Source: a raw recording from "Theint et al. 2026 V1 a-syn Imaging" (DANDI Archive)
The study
Lewy body dementias involve alpha-synuclein aggregates in cortical neurons and impaired visual perception. The authors inject primary visual cortex (V1) of Thy1-jRGECO1a mice with alpha-synuclein pre-formed fibrils, which seed aggregates, or a control solution, and image the awake mice through a cranial window over the following months.

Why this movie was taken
It is one of many sessions of spontaneous or visually evoked activity, not chosen for what it shows. Awake, head-fixed mouse, 1 month after injection; fibrils or control is not stated. Two-photon imaging of upper-layer V1; jRGECO1a brightens when neurons and their processes fire and does not report aggregates. Left: fluorescence. Right: dF/F above each pixel's 30th percentile, black 0% to white +77%; faint flickering grain is photon noise. By protocol, gratings drifting in one of 8 directions appear to the opposite eye for 1 s, with 3 s of gray between; onsets and directions are unknown. Excerpt of 59.6 s, 150 frames about 0.4 s apart, each averaging 4 raw frames; 1.1 µm per pixel. Frames are rigidly aligned and smoothed; motion in depth remains, bleaching is uncorrected, and the picture may be rotated or mirrored.

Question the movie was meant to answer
What activity do V1 neurons show while the mouse views drifting gratings, and does alpha-synuclein pathology affect it?

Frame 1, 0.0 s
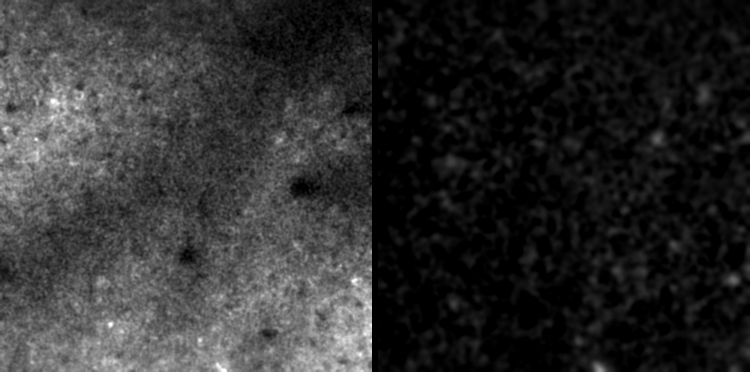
The tissue is upper-layer primary visual cortex in an awake mouse, a felt of dendrites and axons around pyramidal cell bodies, fed by small vessels. In Thy1-jRGECO1a lines the indicator sits mainly in pyramidal neurons [PMC6181368]. When these cells spike, or their dendrites are strongly driven, calcium enters through voltage-gated channels (and NMDA receptors at synapses) and binds jRGECO1a. Its signal halves within about 0.11-0.18 s after a visual response in these lines [PMC6181368], so a brief burst can be almost gone one 0.4 s frame later. Thalamic input and local recurrent circuits normally make many V1 cells prefer particular grating directions, so each stimulus should recruit a different subset. The study asks whether seeded alpha-synuclein, which can disturb presynaptic function, alters that recruitment; this mouse's treatment is unknown.

Fluorescence is dominated by neuropil, but many faint rings are set in it, as expected of cell bodies whose indicator is kept out of the nucleus, so the plane probably runs through layer 2/3 somata. The larger dark gaps are probably vessels in cross-section, the small ones unlabelled cells or nuclei, and the broad dim band is probably the shadow of an overlying vessel.

At this moment the population is near baseline. The clearest signal comes from an elongated structure cut by the field's edge, probably a cell or thick process already active. Elsewhere only faint patches rise above photon noise, so few cell bodies are firing.

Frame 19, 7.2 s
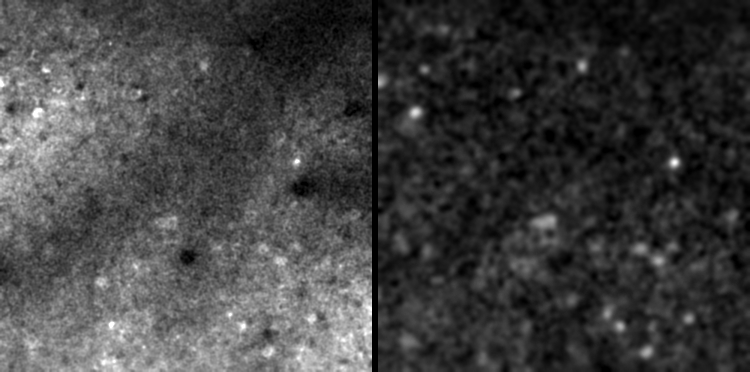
V1 neurons fire in brief bursts with changing membership, and twice about ten of them are active together. Three cells brighten at 0.8-1.2 s and fade by 2.4 s, when a different neuron is brightest. At 2.8 s about a dozen sources are lit, several of them clustered on one side of the field, and most fade within a second. After a quieter spell another dozen, nearly all different cells, are raised at 7.2 s. The active spots are roughly 10 µm wide and some are rings, as when the indicator is kept out of the nucleus.

The elongated structure at the field's edge dims by 1.2 s and is lit again at 3.6-4.4 s. That spacing matches the 4 s stimulus cycle, although one repeat proves little.

Neuropil between the cells is also raised at 7.2 s, after the whole field had dipped by about a tenth at 6.0 s. Shared synaptic drive to many dendrites and axons, following a pause in it, could do this, since indicator this fast can follow such swings; a change in arousal is another possible cause, and a small shift in focus cannot be excluded. Without stimulus times, neither tuning nor a synuclein effect can be inferred.

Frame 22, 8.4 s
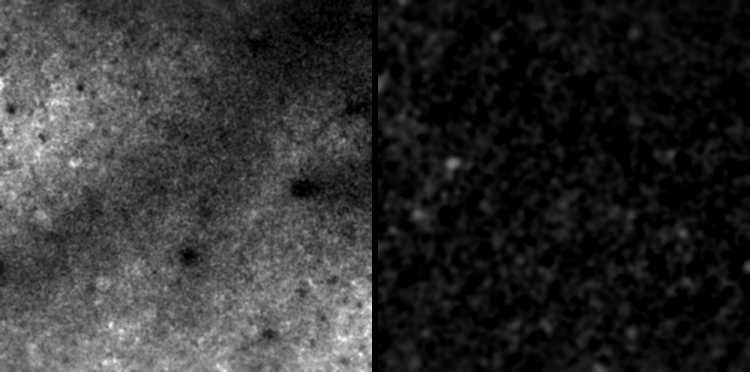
The group of cells active at 7.2 s falls quiet within about a second, and a different neuron takes over. By 7.6 s only a few members remain, dimmer than before. At 8.0 s a previously quiet cell outside that group, in the densely labelled region, brightens sharply, then loses about a third of its signal by 8.4 s, while a fainter neighbour stays weakly raised. A brief burst of spikes followed by calcium clearance explains the fast rise and partial decay. The strongly lit spot beside the dark vessel vanishes in 0.4 s, which also fits a burst, because the signal in these mice can halve in under 0.2 s.

The neuropil falls at 7.6 s, rises again at 8.0 s and falls by 8.4 s across the whole field. Two volleys of input to axons and dendrites could produce this. It comes about 4 s after the milder field-wide rise at 3.6-4.0 s, as a stimulus response should, but so few cycles leave arousal or a small focus shift open.

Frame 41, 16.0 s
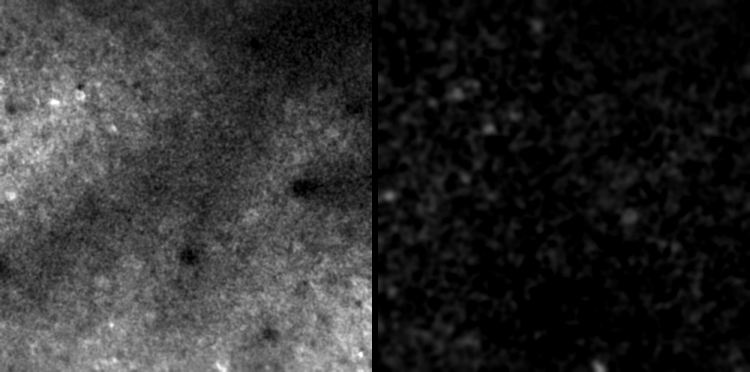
Small groups of neurons take turns firing. At 10.0 s a ring-shaped cell brightens, and it is still faintly lit at 10.8 s. At 12.0 s a neighbour about 25 µm away turns on and stays raised until 14.4 s, outlasting several cells that flash together around it at 12.4 s; about ten scattered sources are lit at 13.6 s. By 14.8 s different cells and some neuropil are raised on that side. The strongest firing then comes from two cells in the densely labelled region: both are bright at 15.2 s, one is gone by 15.6 s, and the ring-shaped one beside a small dark gap holds its signal until 15.6 s and is faint by 16.0 s. Repeated spikes in one cell and a single burst in the other would explain the difference.

The neuropil rise at 14.8 s is local, so clustered synaptic input is plausible. The field-wide dips at 9.6, 12.8 and 14.0 s may be pauses in that input; nothing seen identifies their cause.

The elongated structure at the field's edge is faint at 8.8 s, bright at 12.0-12.8 s and again by 16.0 s. With its earlier lit periods at 0.0 and 4.0 s, that makes five about 4 s apart and about a second long, as gratings would be. This now favours visual drive, though the stimulus times are still unknown.

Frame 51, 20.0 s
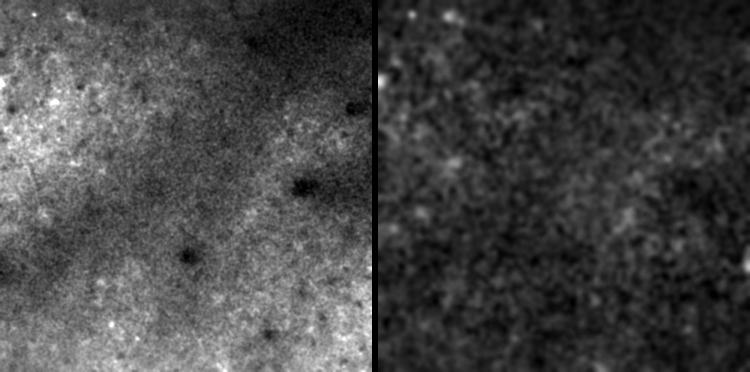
About ten neurons scattered across the field fire nearly together at 17.2 s, after a quiet frame, and most are dim by 18.0 s. A ring-shaped cell beside a small dark gap shows the time course: it is in view at 16.8 s, brightens sharply, holds its signal at 17.6 s, dims at 18.0 s and is nearly gone by 18.4 s, as expected of a burst lasting under a second followed by calcium clearance. Background dF/F falls at 17.2 s, so these cells are not simply riding on raised neuropil. Different cells then take over, while one at the field's edge stays bright from 19.2 to 20.0 s, suggesting more sustained firing.

By 20.0 s the neuropil is raised across most of the field with few bright cell bodies. This comes 3.6 s after a smaller field-wide rise at 16.4 s and about 12 s after the one at 8.0 s, close to steps of 4 s. In layer 2/3 of V1, neuropil follows gratings more reliably than single cells do, and its trial-to-trial fluctuations are correlated over at least 200 µm [PMC5519560], so shared visual input to axons and dendrites is the likelier cause, perhaps amplified by arousal.

The elongated edge structure is bright at 16.4 s and rises again, more weakly, at 20.0 s, so the 4 s rhythm holds.

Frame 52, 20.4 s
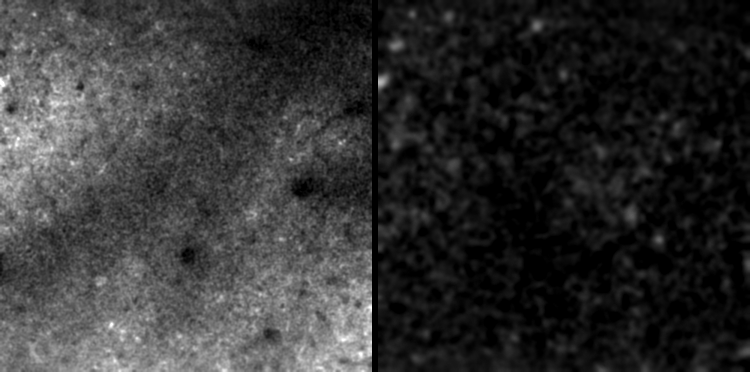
The neuropil response does not outlast 0.4 s: dF/F falls across nearly the whole field by 20.4 s. A short volley of synaptic and dendritic activity would leave this trace, because jRGECO1a in these mice halves its signal in under 0.2 s [PMC6181368]. The vessel gaps do not clearly change, so movement in depth is not needed to explain the fall, although a small shift could go unnoticed.

Against this lower background, a few neurons still look active. One patch near the middle of the field stays raised in both frames, so it may be residual calcium from a cell or dendrite. A compact spot about 40 µm from it stands out only now, probably from a brief burst. Faintly raised neuropil around the middle patch could be leftover local activity. The elongated edge structure has also dimmed. The coordinated part of this event is therefore in the neuropil, with only a handful of cell bodies above it.

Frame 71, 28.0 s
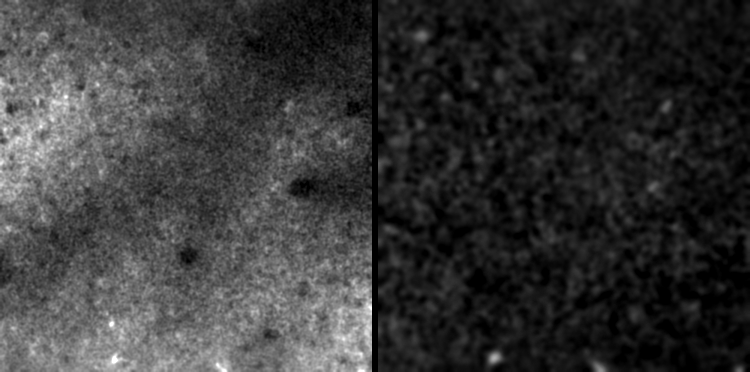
Firing is sparse until about ten cells light together at 23.6 s, and then passes from one neuron to another. Up to 22.8 s only one cell, at 21.2 s, and some faint spots rise above a low background. At 23.2-23.6 s a cell above the dark vessel and one at the field's edge brighten strongly with several weaker ones, and they are gone by 24.0 s. One cell is then lit from 24.8 s, peaks at 25.2 s and fades through 25.6 s. By 26.8 s another, about 100 µm away beside a dark gap, has taken over, and it is gone by 27.6 s. Each stays in place while its surroundings dim and brighten, so bursts of a second or less explain them. A nearby spot is bright throughout but barely registers in dF/F: high indicator content or autofluorescence probably explains its brightness better than firing.

The elongated structure at the field's edge is lit at 23.6-24.4 s and again at 28.0 s, each time with a field-wide neuropil rise, and is dark between. It has now followed every 4 s step since the start, so visual drive is likely: it probably responds to each grating, while no such repetition is apparent in the individual cells described here. A synuclein effect cannot be inferred.

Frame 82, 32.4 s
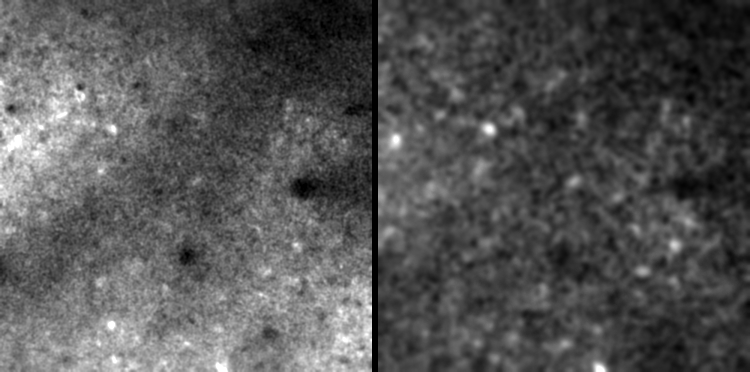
Small sets of neurons fire and hand over again, after about a second in which almost nothing is active. Around 29.6 s dF/F is near zero across the field, late in the interval between two responses of the edge structure. By 30.4 s a ring-shaped cell beside a small dark gap and two cells at the field's edge brighten strongly. The ring cell is dimmer by 30.8 s and gone by 31.6 s while its dark gap stays in view, so a short spike burst followed by calcium clearance fits. Other cells are lit at 31.2 s.

By 32.4 s two compact sources stand far above their surroundings, on top of the largest neuropil rise so far, which builds from 32.0 s over the whole field, reaching about 25% above the excerpt's mean. It falls on the 4 s rhythm but is much stronger than the rise at 28.0 s, so something besides the stimulus, perhaps arousal or running, may be adding to the response.

The elongated edge structure, dark at 30.4-31.2 s, is lit from 31.6 s and bright at 32.0-32.4 s, about 4 s after its last response, which again supports visual drive.

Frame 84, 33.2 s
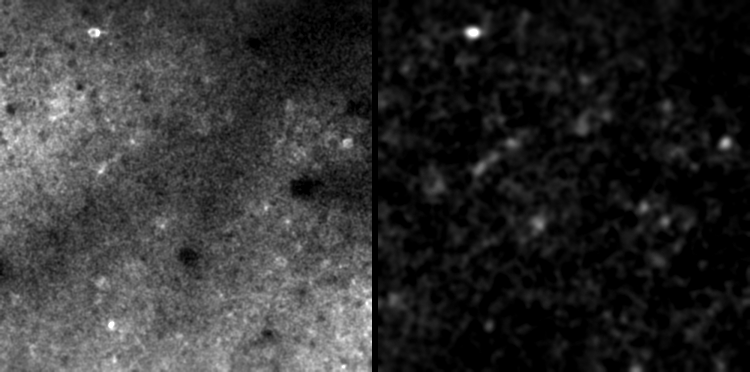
A new set of neurons fires as the previous one falls quiet. The two compact sources bright at 32.4 s dim by 32.8 s and are nearly lost by 33.2 s, a stepwise decline compatible with calcium clearance after brief bursts. Other cells brighten at 32.8 s. By 33.2 s a ring-shaped cell has jumped from background to the strongest signal in the field, and a second cell stands out near the opposite edge, probably as each fires a burst of spikes.

A thin, straight process tens of micrometres long also lights up, beginning as faint beads at 32.8 s. It is probably a dendrite carrying calcium from back-propagating spikes or synaptic drive, though whether it belongs to an active cell body is unclear.

Neuropil dF/F collapses by 33.2 s and the elongated edge structure fades with it, as both did after the earlier responses. The end of a one-second grating response would look like this. The cell bodies outlast the neuropil, so some of them fire late in the response or independently of it.

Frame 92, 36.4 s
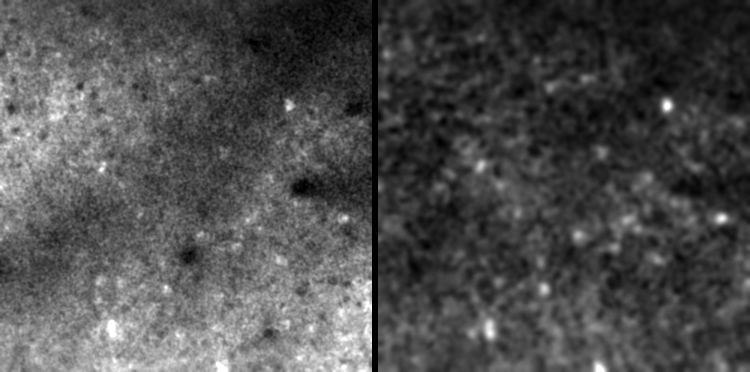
The population has become more active: over these three seconds six to fifteen sources are lit in each frame, against about five before 32 s. The ring cell that dominated at 33.2 s is half as bright at 33.6 s and gone by 34.0 s, as after one burst. At 33.6-34.0 s over a dozen scattered cells are lit, mostly new, and by 34.4 s most are lost. At 35.2 s a second crowd of about fourteen appears, including a cluster of small sources that is still lit at 35.6 s.

One cell, first seen at 32.8 s, is bright in every frame from 34.0 to 36.4 s while its surroundings dim and brighten. Repeated spiking, which would keep refilling the cell with calcium, explains this better than one burst. A short, bar-like structure in the densely labelled region, perhaps a dendrite or tilted cell, stays lit for about a second, then fades.

The elongated edge structure, which until now darkened between its responses, stays lit from 33.6 s and is brightest at 36.4 s, 4 s after its last peak. A stimulus response riding on sustained drive would do this; running or arousal, which can raise V1 responses, is a plausible source but is not recorded. The neuropil rise at 36.4 s falls on the same cycle.

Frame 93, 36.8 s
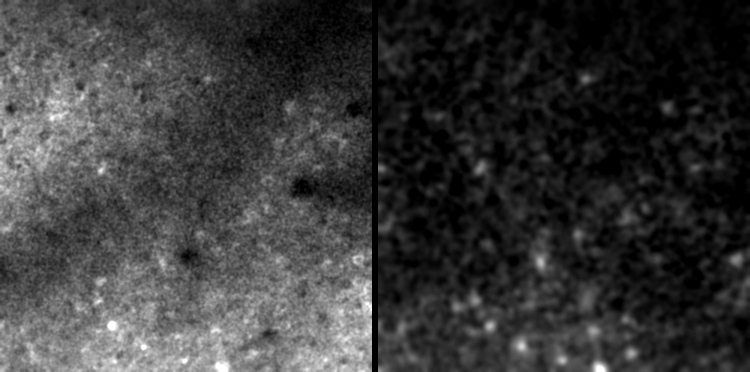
The neuropil response ends while many cells keep firing. The signal raised at 36.4 s drops across nearly the whole field within 0.4 s, as it did after the response at 32.4 s, and the surrounding tissue looks much the same in both frames, so a short volley of input that has stopped explains the fall better than movement in depth. An elongated bright structure near the densely populated edge becomes a compact round spot; one of two adjacent sources going quiet would produce that.

Along that same edge, several compact sources appear together against a low background. They could be a local group firing late in the response, or cells whose activity was hidden by the bright neuropil. The elongated edge structure stays brightly lit in both frames, so its calcium remains high.

Elsewhere, the cell that had been active since 34 s falls to less than half its signal, which calcium clearance alone can do in 0.4 s. About ten sources remain above background, so the raised activity of the last seconds has not ended with the neuropil response.

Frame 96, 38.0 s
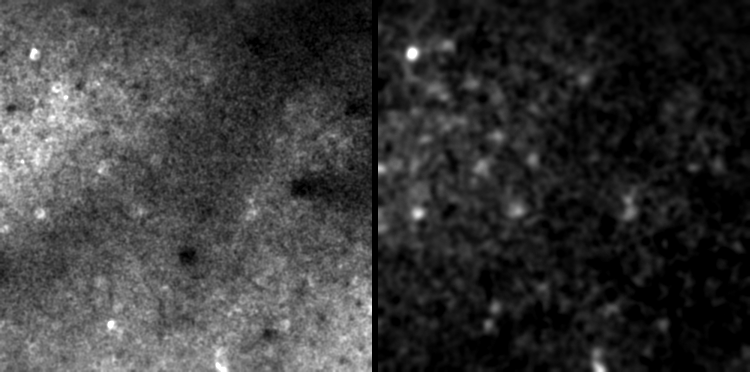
Neurons keep firing one after another, and then a regional rise appears on the other side of the field. Most of the compact sources that appeared along the edge at 36.8 s dim or vanish by 37.2-37.6 s, as after brief bursts. One cell stands out at 37.2 s, then a ring-shaped cell near the dark vessel at 37.6 s. The ring cell fades to a weaker patch by 38.0 s, as expected from a short burst followed by calcium clearance. The elongated edge structure stays lit throughout, and an attached streak comes into view, probably a process.

At 38.0 s a cell in the densely labelled region jumps to the strongest signal in the field, with another lit below it and neuropil raised around them. Local shared input could recruit this group, although a small uneven focus shift could add to it. It comes about 2 s after the last field-wide rise, midway through the 4 s cycle, so it is more likely internal activity than a response to grating onset.

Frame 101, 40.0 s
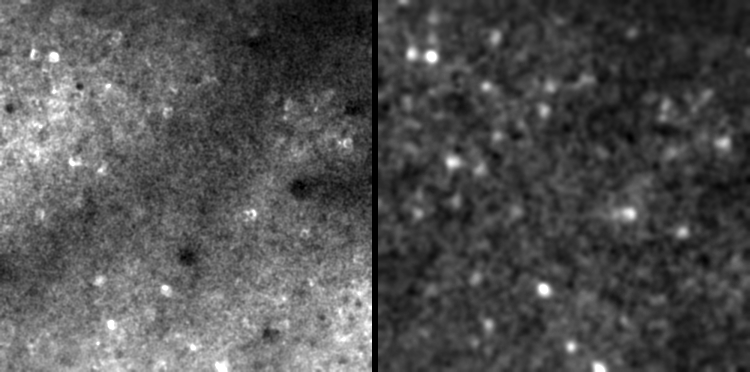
V1 neurons keep handing activity from one to another for nearly two seconds, then well over a dozen cells light up together at 40.0 s. The cell that dominated at 38.0 s is brighter still at 38.4 s, is weak by 38.8 s and then nearly disappears. At 40.0 s it is lit again beside a brighter neighbour about 20 µm away. The cell that fired repeatedly from 34.0 to 36.4 s also returns: it rises at 38.4 s, peaks at 38.8 s and fades over the next frames, a time course that suits a short burst of spikes followed by calcium clearance.

At 38.4 s about sixteen sources are lit while background dF/F falls, several strung along one side, so the high cell activity that began near 33 s continues. At 40.0 s one member was already brightening at 39.6 s, which supports firing, and the neuropil rises over the whole field at the same time. The rise comes 3.6 s after the one at 36.4 s, in step with the recurring cycle, so a stimulus response is the likelier cause. The elongated edge structure had dimmed by 39.2 s and brightens again at 40.0 s, as it has on each cycle.

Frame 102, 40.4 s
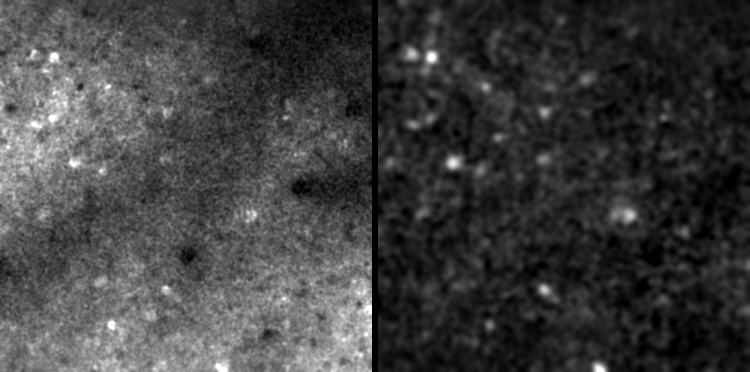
Part of the group recruited at 40.0 s is still active 0.4 s later, so it consists of firing cells and is not just raised background. The neighbouring pair in the densely labelled region, another cell deeper in that region and a cell at the field's edge all stay bright while neuropil dF/F falls around them. The deeper cell even gains on its surroundings, as if still spiking. It is the cell that fired at 8.0 s, also about 4 s after an earlier field-wide rise, so it may respond to some gratings and not others.

Other members decline unevenly. One compact cell dims but keeps its place, and a short streak beside it could be a process. Another is reduced to a faint residue, and one near the opposite edge is lost. With a half-decay under 0.2 s [PMC6181368], these drops need only that the cells stopped spiking at different moments.

The neuropil fades faster than the active cells, as after the earlier responses. A central source changes from one dominant spot to two lobes, perhaps two touching cells, one of which has gone quiet. Two newly bright spots in the dense region are probably fresh firing.

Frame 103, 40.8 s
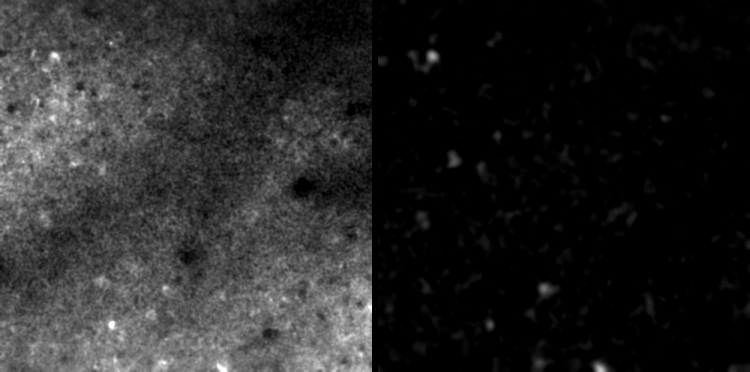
The group that lit up at 40.0 s mostly falls silent, and the neuropil drops with it. Neuropil dF/F falls to near zero across the whole field within 0.4 s, to below its usual level. Fast indicator decay allows this if input to axons and dendrites stopped, and the anatomy shows no clear change: the same dark gaps and faint cell rings stand out, with more contrast between cells now that the haze has gone. The fall goes beyond the end of a response, so activity may be suppressed after the long active spell; an optical cause such as a small shift in focus cannot be excluded.

A few neurons still rise above this lowered background. The brighter member of the neighbouring pair, the elongated edge structure and the compact cell with the short streak persist, so their calcium probably remains high from recent spiking. The pair's other member shrinks to a faint hooked outline, and the cell deeper in that region dims, as clearance would produce. The two-lobed central source is nearly gone. No new neuron clearly fires.

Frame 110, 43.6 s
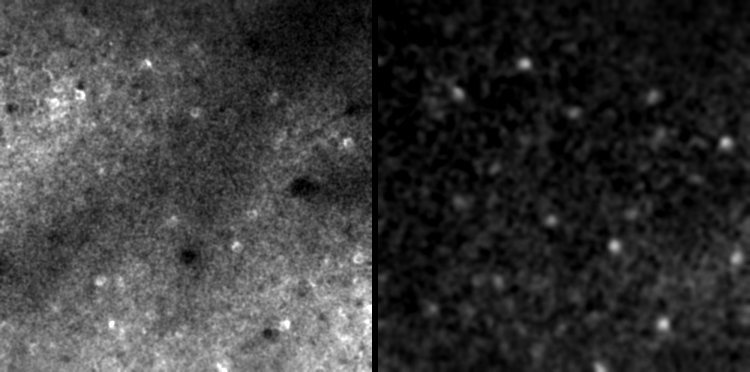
V1 activity sinks to its lowest point of the excerpt, then neurons fire again one after another until about ten scattered cells are active by 43.6 s. The last cells from the 40.0 s group disappear by 41.6 s, and the neuropil dims over more than a second to about a quarter below the excerpt's mean, while the dark gaps stay in place. It recovers by 42.8 s. A pause in firing and input after eight seconds of high activity is plausible, for instance as the animal stops moving or inhibition outlasts excitation; this is a guess, and an optical change is not excluded.

The clearest firing is in a ring-shaped cell near the dark vessel, the one also bright at 33.2-34.0 and 39.6 s. It jumps to the strongest signal at 42.8 s, then dims stepwise through 43.6 s even as background dF/F rises, so its firing winds down over about a second. Two neighbouring cells peak at 43.2 s and are faint by 43.6 s, when others replace them.

This staggered recruitment shows real firing. The elongated edge structure is dark at 41.6 s and lit again at 43.6 s, about 4 s after its return at 40.0 s, so the visual rhythm survives the lull.

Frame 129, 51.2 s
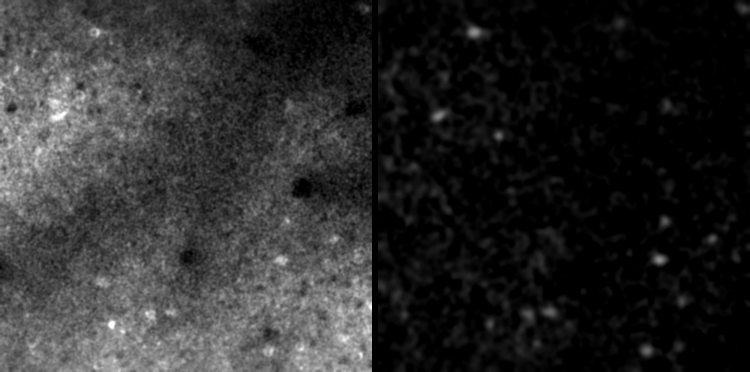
Neurons return to sparse firing with changing membership. The group lit at 43.6 s is largely gone by 44.8 s, when two other cells dominate; one of them, in the densely labelled region, also fired at 8.0 and 40.0-40.4 s. At 45.6 s a ring-shaped cell beside a small dark gap is the brightest. At 46.0 s about a dozen sources are lit, only a few of them shared with 43.6 s, no more overlap than between other busy moments, so a recurring ensemble is not supported.

Single cells show the clearest firing. A ring-shaped cell appears at 46.0-46.4 s and brightens by 46.8 s, and another peaks at 47.6 s. The cell that fired at 25.2 s is bright from 44.8 s, peaks at 45.2 s, is lost by 46.0 s, peaks again at 48.8 s and then stays weakly active to 51.2 s, as after repeated bursts. Its two peaks are 3.6 s apart, close to the stimulus cycle.

The elongated edge structure is lit at 44.0 and 48.0 s, keeping the 4 s rhythm, with an extra rise at 45.6-46.0 s that shows it is not driven by the stimulus alone. By 51.2 s mostly different, scattered cells are lit.

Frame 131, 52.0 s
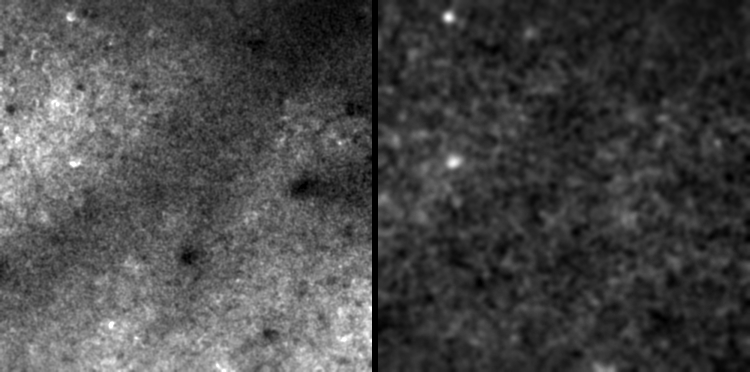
Most of the neurons lit at 51.2 s drop out within 0.4 s, and then neuropil rises across the whole field at 52.0 s. At 51.6 s one ring-shaped cell near the lower dark gap is slightly brighter while its neighbour is lost, which suits separate firing. By 52.0 s the ring cell is gone too. The neuropil rise arrives 12 s after the one at 40.0 s, three stimulus cycles, and the elongated edge structure, dark at 51.2 s, brightens from 51.6 s. Shared visual drive to dendrites and axons is therefore the likeliest cause, although a movement or arousal change triggered by the grating would follow the same timing.

Two compact cells now stand well above this background: a ring beside a small dark gap and another in the densely labelled region. Both were absent 0.4 s earlier, so each has probably just fired a burst. The second is the cell lit at 8.0, 40.0-40.4 and 44.0-44.8 s, each time near the start of a cycle, so it probably responds to some of the gratings and not others. Which directions drove it is unknown.

